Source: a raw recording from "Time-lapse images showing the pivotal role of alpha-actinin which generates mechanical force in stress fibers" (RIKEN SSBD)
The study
The authors compare mouse C2C12 myoblasts expressing an shRNA against all four isoforms of the actin crosslinker alpha-actinin (a knockdown, although files are named actKO) with cells expressing a non-targeting shRNA. The dataset holds confocal time-lapse of stress fibers, FRAP of GFP-actin, and phase-contrast migration movies on glass or soft 2.3 kPa polyacrylamide gel.

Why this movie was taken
It is one of several control recordings in the single-cell migration assay. Live non-targeting shRNA cells were seeded sparsely on fibronectin-coated glass and grown overnight. Grey is phase contrast (Nikon BioStation IM, 37 C, 5% CO2), with no fluorescent marker. There is one panel: 25 frames, 10 min apart, 0 to 240 min; 0.441 µm per pixel, field 353 x 265 µm. No stimulus or drug is recorded. Of 7 focal planes 2 µm apart, one is shown throughout, so parts of cells may be out of focus. Contrast is fixed, so bright halos can clip; drift and background are uncorrected. Whole-field brightness changes are probably instrumental, and stationary blurred rings or shading probably out-of-focus material or optics (both inferred).

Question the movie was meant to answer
How do control cells move and change shape on glass over four hours, for comparison with knockdown cells?

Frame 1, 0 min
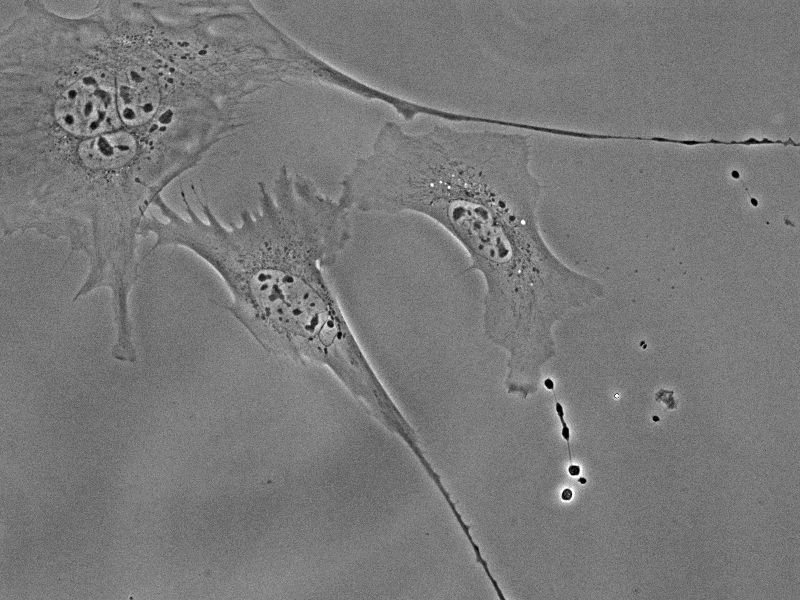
These are mouse C2C12 myoblasts, muscle precursors that crawl on fibronectin through integrin adhesions. In such cells, actin polymerisation pushes the front forward, while myosin II pulls on stress fibers crosslinked by alpha-actinin and anchored at adhesions, and the rear must let go for the cell body to advance. These controls keep their alpha-actinin, so the movie sets the baseline for protrusion, retraction and displacement on stiff glass. Phase contrast shows cell outlines and organelles but cannot resolve the crosslinker or report force.

At the start the cells are well spread and already polarised. The central myoblast has a broad, finger-edged front facing its neighbours and a long, tapering process behind its nucleus, probably a rear still held by old adhesions. The myoblast beside it is thin and flat, with concave edges between pointed corners, as expected when contractile tension is borne at discrete adhesions. Beaded strands beyond its narrow end may be membrane left by a migrating cell, though one frame cannot show whose. The largest cell holds three closely pressed nuclei with no visible border between them, so it is probably multinucleate, from failed division or fusion. Dense nucleoli and intact nuclear outlines indicate interphase. Neighbours touch or overlap, so contact may influence their movement. Direction and speed cannot yet be judged.

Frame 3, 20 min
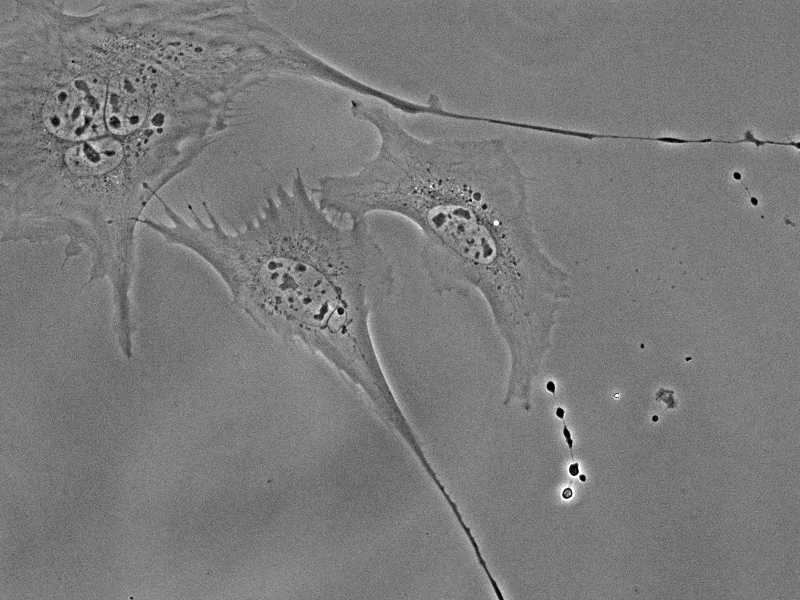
The myoblasts are redirecting protrusion while their bodies start to move. The thin, flat cell's nucleus advances about 8 µm toward the central cell, and its far corner pulls in by roughly 15 µm, as expected when old adhesions release under myosin II tension. Its broad front splits into two arms around a newly concave edge, so protrusion there has become local.

Both cells also push out lamellae along previously smooth sides. By 10 min each has a dense, ruffling edge, and by 20 min these have become thin, spread sheets, probably driven by Arp2/3-branched actin. Meanwhile their overlap thins to a small gap crossed by strands, probably retraction fibres. Contact inhibition could be steering protrusion, but the flat cell still moves toward its neighbour.

The central cell's nucleus shifts about 6 µm away from its still-extended tail. The three clustered nuclei move together, which supports a shared cytoplasm. The beaded strands barely move, so these displacements are not stage drift.

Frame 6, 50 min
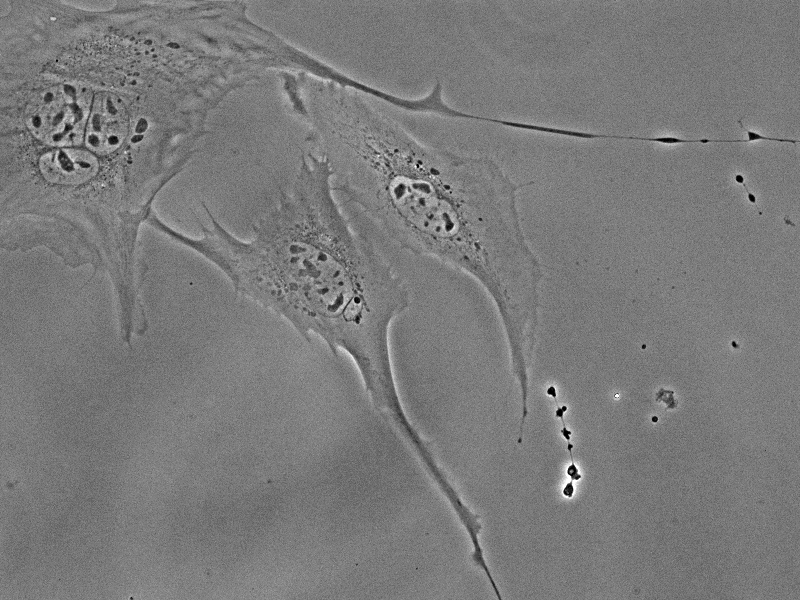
The flat myoblast is settling a contest between two fronts and turning. At 30 min its arm near the multinucleate cell's long process carries a broad, ruffling lamella, while the other still overlaps the central cell. By 50 min that second arm has withdrawn, leaving fine strands along the side, and one lamella reaches the process. Shared actin supply, membrane tension or contact inhibition could favour one front, but the movie cannot separate these. The nucleus moves about 20 µm, first toward the central cell, then veering toward the new front. Its two-cornered trailing end narrows into a single thin tail whose tip extends before stalling, so the cell elongates.

The central cell's finger-edged front shrinks to two narrow arms. Its nucleus shifts about 10 µm toward the flat cell, and a ruffling swelling travels outward along its tail. I earlier took that tail for a passive rear; it is evidently protrusive, so its polarity is unsettled.

The three clustered nuclei again shift together, by about 10 µm.

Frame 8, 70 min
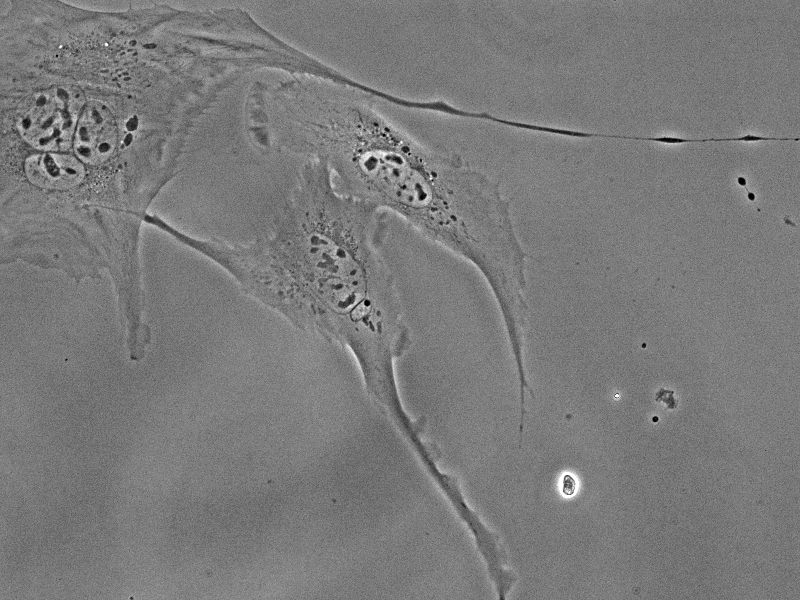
The flat myoblast now commits to one front: the lamella facing the multinucleate cell ruffles and spreads about 20 µm by 60 min, then stalls. Its nucleus keeps following, about 18 µm over the interval, while the tail tip stays put, so the trailing cytoplasm thins into a strand. Body advance is outrunning rear release, probably because myosin II pulls against tail adhesions that have not let go.

The central cell remains bipolar. It withdraws a side spike toward its own body, yet a thin lamella opens along its tail by 60 min and several ruffles line it by 70 min, supporting a protrusive tail. Another ruffling lamella grows on its flank facing the flat cell, and its nucleus shifts about 8 µm that way.

The beaded strand beyond the flat cell's tail collapses over some 40 µm into one rounded, phase-bright body. It was evidently under tension, probably an attached cell fragment that lost its anchorage, so my earlier idea of inert residue was too simple.

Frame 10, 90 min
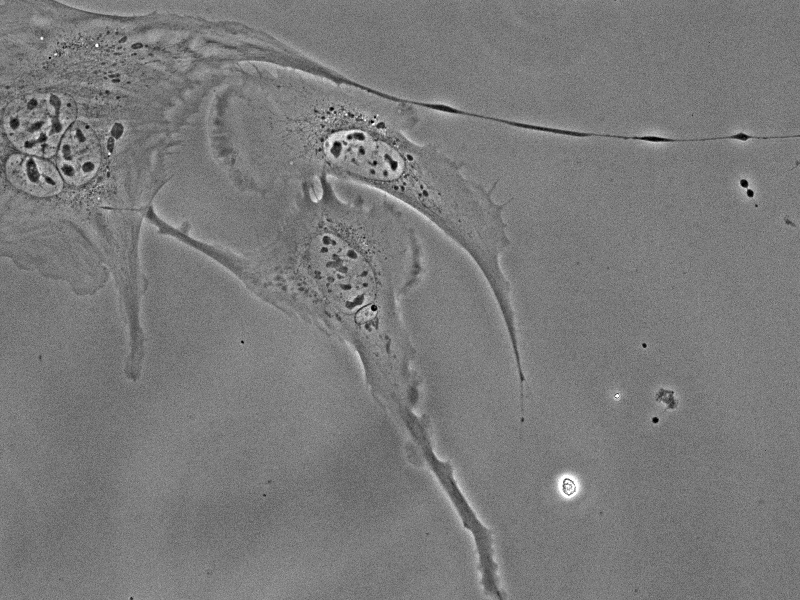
The flat myoblast has turned front commitment into translocation. Its front stays irregular at 80 min, with one dense edge and a folded ruffle, then opens by 90 min into a broad ruffling arc about 16 µm ahead. The stall I noted was a pause. Its nucleus keeps pace, moving about 17 µm, so the body is not merely stretching. The outer flank withdraws, leaving short spikes, probably retraction fibres. The fine thread beyond the tail holds until 80 min, then shortens by about 12 µm: rear release has begun, but only at the tip, probably as myosin II pulls the last adhesions loose.

The central cell remains split between directions. Its fingers withdraw where the flat cell passes while its flank lamella spreads about 17 µm, and cytoplasm widens the tail's base. The far tail thins at 80 min and refills by 90 min, yet the nucleus shifts only 3–4 µm, suggesting that competing protrusions largely cancel.

The multinucleate cell extends its narrow process by about 10 µm, while its nuclei shift together away from the advancing flat cell.

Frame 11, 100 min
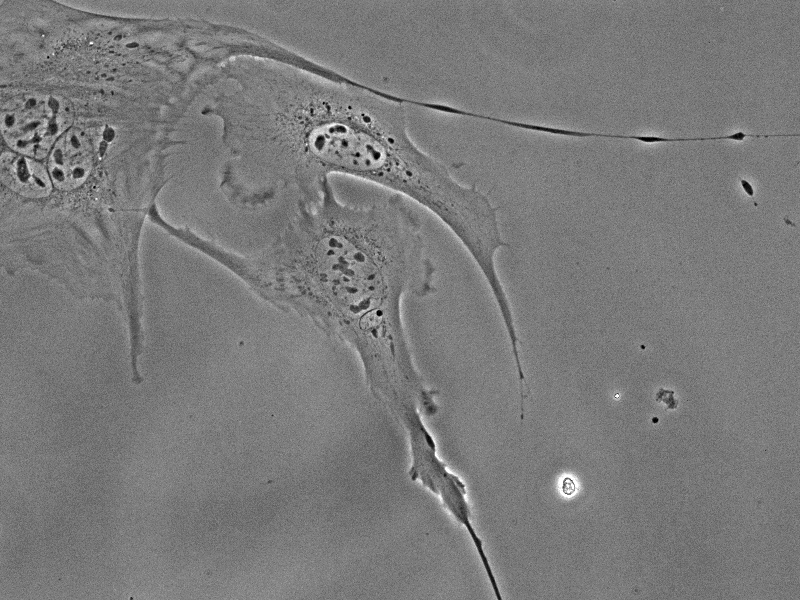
The flat myoblast keeps translocating, but its front no longer leads. Its nucleus advances about 9 µm while the broad arc barely gains ground and splits into two ruffling segments, so the body is catching up with a paused lamella. Contact with the multinucleate cell could be restraining the front, although an earlier pause resolved by itself. The tail tip stays where it was, so rear release has also paused and appears to proceed in steps.

The central cell changes most along its tail. The ruffles that lined the far stretch disappear and it becomes a smooth, thin strand, while cytoplasm thickens into an irregular swelling nearer the body. Protrusion there has probably given way to contraction and inward flow, although this tail has thinned and refilled before. Its flank lamella advances about 4 µm and the nucleus follows by about 3 µm, so the flank may be gaining the advantage.

The multinucleate cell's lower margin keeps spreading: its rounded lobe flattens and fills the corner beside the narrow lower process, forming a thin sheet there even as the nuclei drift the other way.

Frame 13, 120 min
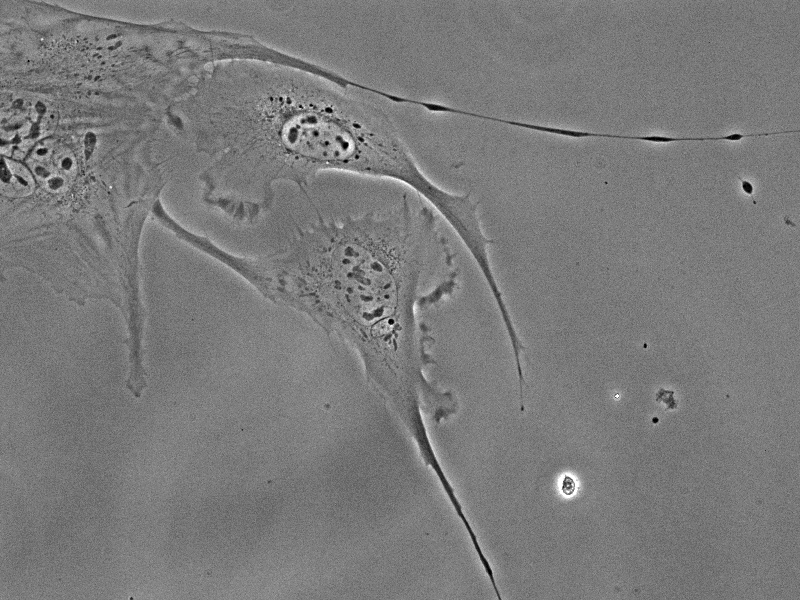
The central myoblast is resolving its competing protrusions in favour of its flank. Its tail ruffles were transient: by 110 min the irregular swelling has smoothed into a dense spindle, and by 120 min that cytoplasm has drained into a thin strand. Over the same interval the flank lamella advances about 10 µm and new ruffles fill the formerly smooth concave edge below it. The nucleus shifts about 8 µm toward the flank and tail base, supporting the flank's advantage. Actin or membrane freed from the tail may feed this growth, but that is a guess.

This cell also withdraws from the flat myoblast, their overlap becoming a gap crossed by fine strands, probably retraction fibres. On its opposite side, the fine thread that its long process lays over the multinucleate cell shortens by about 7 µm, so this end is starting to let go.

The flat cell's pause ends. Its upper ruffle advances about 15 µm to the multinucleate cell's border while a second lobe swings about 10 µm toward the central cell's long process, so contact has not stopped protrusion. Its nucleus advances about 13 µm, but the tail tip retracts only about 3 µm, so rear release still lags.

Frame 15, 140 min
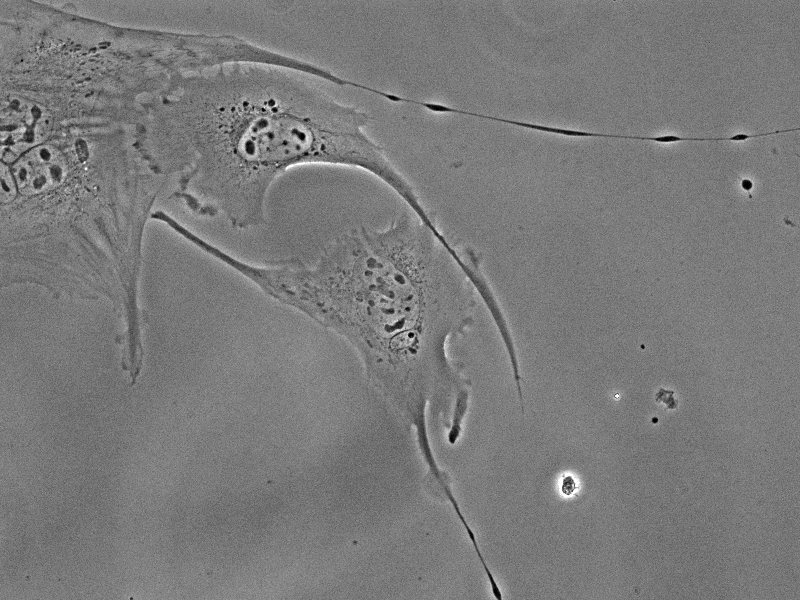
The flat myoblast crawls onto the multinucleate cell while its rear stays anchored. Its nucleus advances about 19 µm, at similar speed in both 10-minute steps, and its upper lamella now overlaps the neighbour's border, so contact has not halted it. Its lower lobe reaches the central cell's long process at 130 min, then shifts its ruffling forward. The tail tip is stationary. By 130 min the spiky web along the tail has collapsed into a compact knot, and by 140 min the strand there is thin, probably because side adhesions let go before the tip's.

The central myoblast now moves toward its flank. Its ruffled flank spreads into a continuous sheet by about 10 µm, leaving one dense fold near the tail, while the opposite upper margin pulls in. The long process loses the last of its thread over the multinucleate cell by 130 min and thins into a dense shaft with a blunt tip, which still holds at that cell's edge; its anchorage is evidently being whittled down from the far end. The nucleus follows by about 10 µm, carrying a small adjoining compartment, possibly a micronucleus.

The multinucleate cell's nuclei shift a few micrometres further away, yet its lower margin holds or spreads slightly, so the cell body is moving within its footprint rather than withdrawing.

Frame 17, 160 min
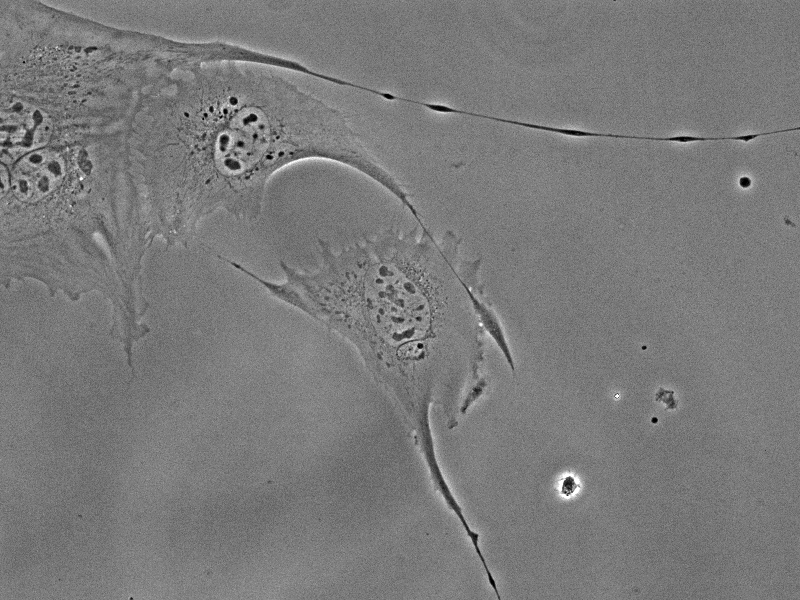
The central myoblast frees its long process, completing the rear release that the opposite flank had lacked. By 150 min the dense shaft beside the multinucleate cell has recoiled by some 60 µm, leaving a short stub and a fine thread. Its tip adhesion probably detached under myosin II tension, although the flat cell's nearby lobe could have disturbed it. The thread then partly thickens. The flank advances by about 15 µm across the flat cell's tail, while the upper margin stays serrated, as expected of a retracting edge. The nucleus moves only about 5 µm, perhaps because the lower tail still holds; that tail refills, so its drainage was reversible.

The flat myoblast's nucleus advances about 15 µm, slowing slightly, and turns from lying across the cell to nearly upright. Its front ruffles settle into a flat sheet over its neighbour. The tail tip finally slips, by about 18 µm and mostly after 150 min, while the middle thins to a thread and cytoplasm gathers in a distal swelling, so the rear is moving but not yet recovered.

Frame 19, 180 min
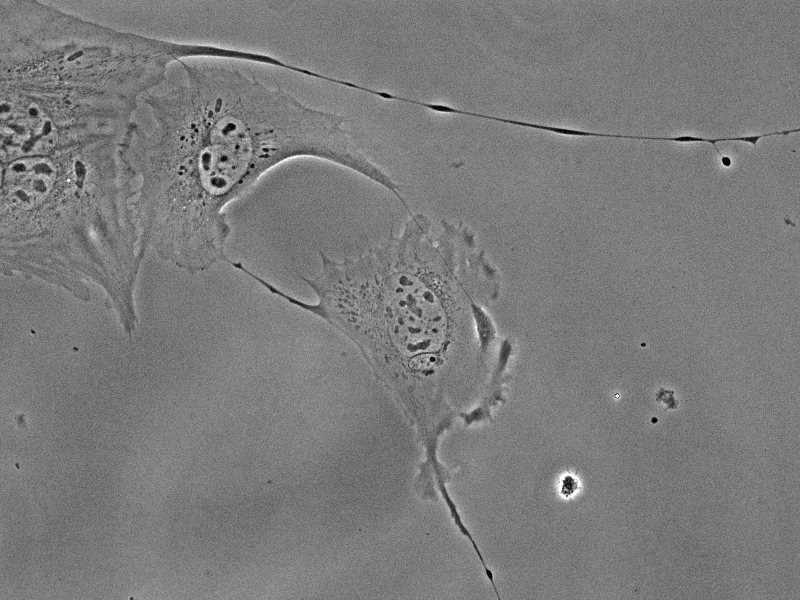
The flat myoblast is slowing and narrowing: its nucleus advances about 10 µm, against 15 µm before, because its front has stopped gaining ground over the multinucleate cell. By 170 min the lamella beside the central cell has withdrawn by roughly 25–30 µm, leaving a smooth concave edge, as expected when contractile cortex spans fewer adhesions; a small ruffle then appears there. At the rear, the distal swelling shortens and its tip retracts about 15 µm, yet a fine thread still links it to the body, so release is continuing but incomplete.

The central myoblast holds its new polarity. Its flank ruffles along an arc, advances about 12 µm and spreads past the flat cell's swelling, while its nucleus follows by about 9 µm. The opposite stub is drawn into a beaded strand, so that side is now clearly a rear. The lower tail's dense shaft thins again, while a transient ruffle midway along it gives way to a thin lamella nearer the body, so it remains protrusive.

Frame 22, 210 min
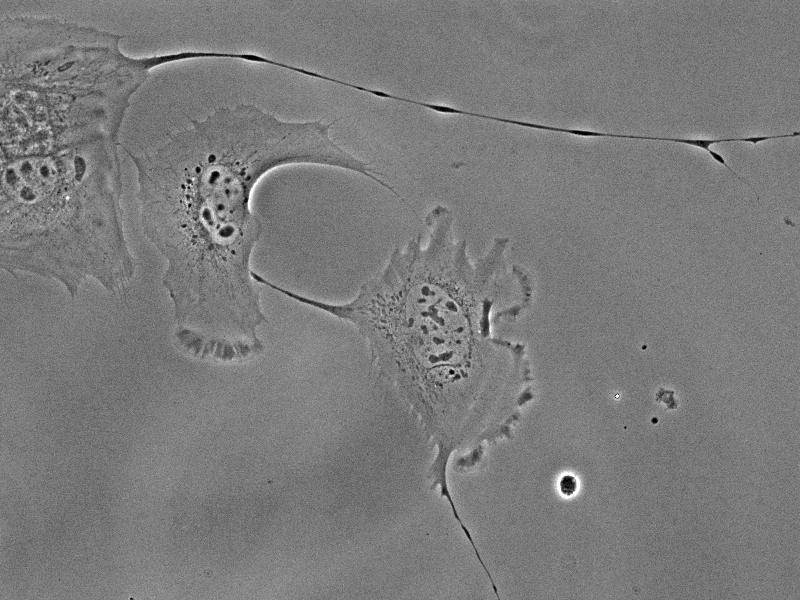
The flat myoblast repolarises: it gives up the front over the multinucleate cell and builds a new one about a right angle away. By 190 min ruffles appear on its lower side; by 200 min they form two separate lobes, and by 210 min these have merged into one broad lamella about 40 µm beyond the old edge, probably Arp2/3-driven. Its nucleus follows by about 20 µm, while the overlap with the neighbour opens into a gap and the upper margin becomes serrated. Contact inhibition could explain this, acting late, but the multinucleate cell is also withdrawing its own margins. The flat cell's tail frays and its distal swelling stays behind, so rear release may be leaving a fragment.

The central myoblast keeps its heading: its nucleus and flank each advance about 10 µm, and its front divides around that swelling. Its lower tail ruffles at 190 min, then thins.

One multinucleate-cell nucleus turns granular while its neighbour keeps clear nucleoli; nuclear overlap or chromatin change could explain this.

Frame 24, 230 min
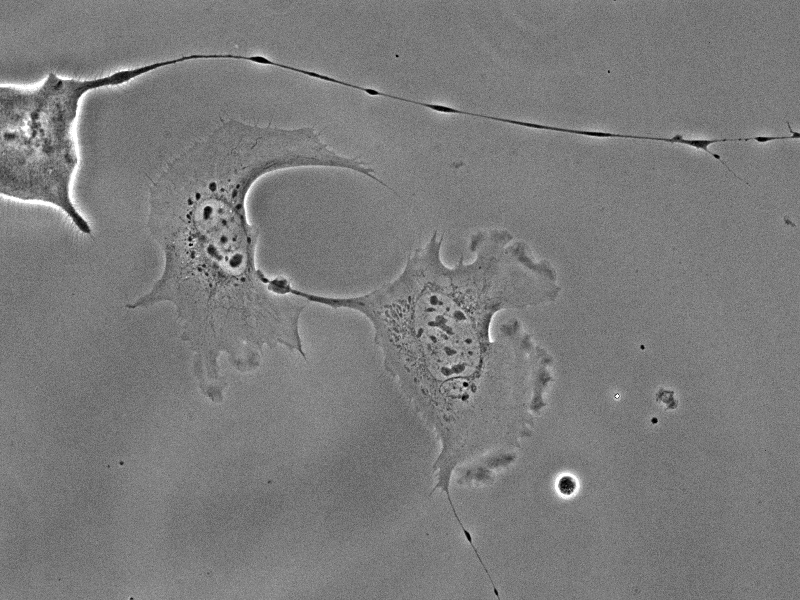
The multinucleate cell rapidly contracts and thickens, probably entering mitosis. By 220 min its thin margins have drawn in, its visible edge is fringed with retraction fibres and clear nucleoli are lost from both visible nuclei. By 230 min it is compact and phase-bright at the rim, its upper border about 33 µm and its lower border about 40 µm inward. Mitotic cells round by loosening adhesions and raising cortical tension, and the granular nucleus I noted at 210 min now looks more like condensing chromatin than nuclear overlap. Interphase cells that detach also round by cortical contraction and leave retraction fibres (PMC10165398), so the nuclear change, which preceded rounding, is the stronger evidence. Stress or detachment remains possible: no chromosomes resolve, and the field cuts the cell. Its long beaded process stays attached.

The flat myoblast continues its turn. Its ruffling swings toward the central cell at 220 min, then gives way to narrower lobes pointing forward, while its nucleus advances about 14 µm, mostly in the first step.

The central myoblast's two front lobes gain about 8–12 µm, still split by a notch. The dense swelling there thins to a bar, then disappears, its fate unclear. A bead gathers on its rear strand, suggesting recoiling cytoplasm.

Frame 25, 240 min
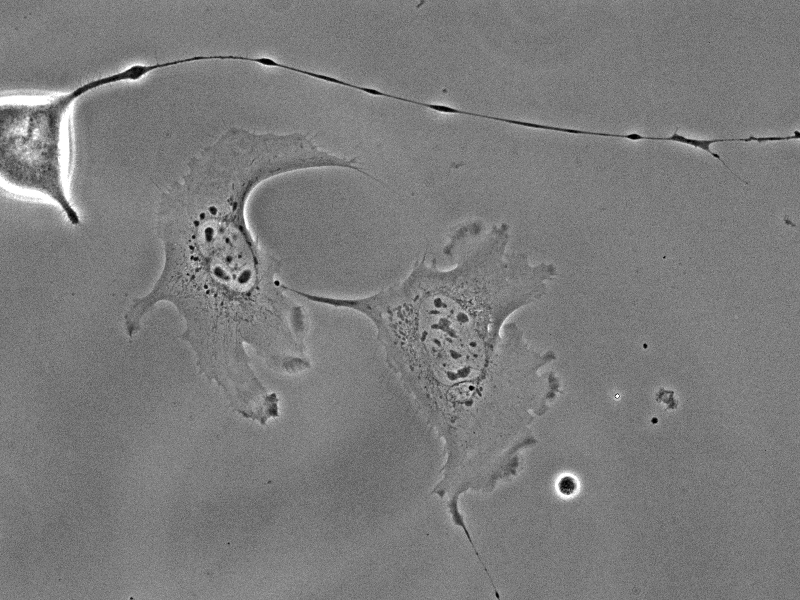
The multinucleate cell keeps rounding up. Its upper and lower borders draw in by a further 8–10 µm, a thick phase-bright rim shows that it is getting taller, and its short lower process recoils by about 8 µm. Mitotic entry remains the likeliest reading, but no chromosomes resolve before the movie ends. Its long process stays anchored, and a swelling slides outward along it by about 8 µm, so some cytoplasm is still in transit there.

The flat myoblast holds its new heading: the nucleus advances about 9 µm, the leading lobe extends about 10 µm and a ruffling sheet opens beside it, while the opposite margin retracts by about 5 µm.

The central myoblast slows. Its nucleus moves only 2–3 µm and its front ruffles break up, though the lower lamella still spreads. The rear-strand bead shrinks to a dot, probably draining bodyward.

Over four hours the flat cell's nucleus has covered about 175 µm and the central cell's about 85 µm, with no long stop in either. In these alpha-actinin-containing controls the body therefore advances almost continuously, while changes of front and rear release come in bursts, with the rear lagging behind protrusion.

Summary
These myoblasts crawl by extending lamellae, probably through actin polymerisation, while contraction advances the body and adhesions delay the rear. From 0 to 50 min the flat cell's two fronts compete and one wins. Its nucleus then travels toward the multinucleate cell until about 160 min, with its lamella overlapping that neighbour and a tail that releases in steps behind. It slows around 160–170 min and builds a new front about a right angle away by 210 min, which it still follows at 240 min.

The central cell begins with protrusions on several sides. Its flank gains the advantage by 120 min. Its opposite process loses its fine end thread by 130 min and recoils by 150 min. It then advances behind a ruffling front, although its lower tail remains attached.

The multinucleate cell stays spread until about 210 min, then contracts sharply by 220–230 min and is compact and phase-bright at 240 min, probably entering mitosis. Adhesion, contraction and actin roles are inferred from shape and known biology, since nothing is labelled.

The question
The movie answers this partly. Followed every 10 min, the flat cell's nucleus covers about 175 µm (44 µm per hour) but ends about 112 µm from its start, having turned after about 170 min. The central nucleus covers about 85 µm and ends about 72 µm away, so it is slower but straighter. Both bodies keep moving while lamellae split, ruffle and withdraw and tails outlast body advance (70, 120, 180 min), so protrusion and rear release are more intermittent than displacement. Control motility varies widely: four nuclei tracked in two other control recordings on glass covered only about 31–46 µm and ended about 8–25 µm from their starts, so these two cells are fast and not a typical baseline. Only two cells are trackable here, they touch neighbours, and the third is cut by the field edge and rounds up. No knockdown cells are compared here, so no effect of alpha-actinin can be judged.

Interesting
1. The multinucleate cell rounds after 210 min but keeps a long, beaded, anchored process. If this is mitosis, adhesion may persist and guide respreading or division. Mitosis is likely but unproven: detaching interphase cells also round and leave retraction fibres (PMC10165398), though here one nucleus turned granular before rounding. Fused myotubes are normally postmitotic (PMC12508123), so mitosis would favour failed division over differentiation as the origin of the extra nuclei. Longer imaging with H2B and paxillin reporters would test it, and could reveal multipolar division.

2. A small compartment stays beside the central nucleus in every frame and travels with it. It may be a micronucleus or nuclear lobe from faulty division (moderate confidence). DNA, lamin and centromere staining, with serial sections, would distinguish these from a vacuole.

3. Two beads near the multinucleate cell's process draw together from 0 to 90 min and form one body by 100 min, which has rounded up by 160 min. It lies closer to the process at 170 min, hangs from it by a thread at 180 min and flattens into a side branch from 190 min; that branch is thin at 240 min. The cell may be recovering tethered cytoplasm (high confidence for coalescence, low for reabsorption). Membrane and cytosolic dyes, plus photobleaching, would test continuity.

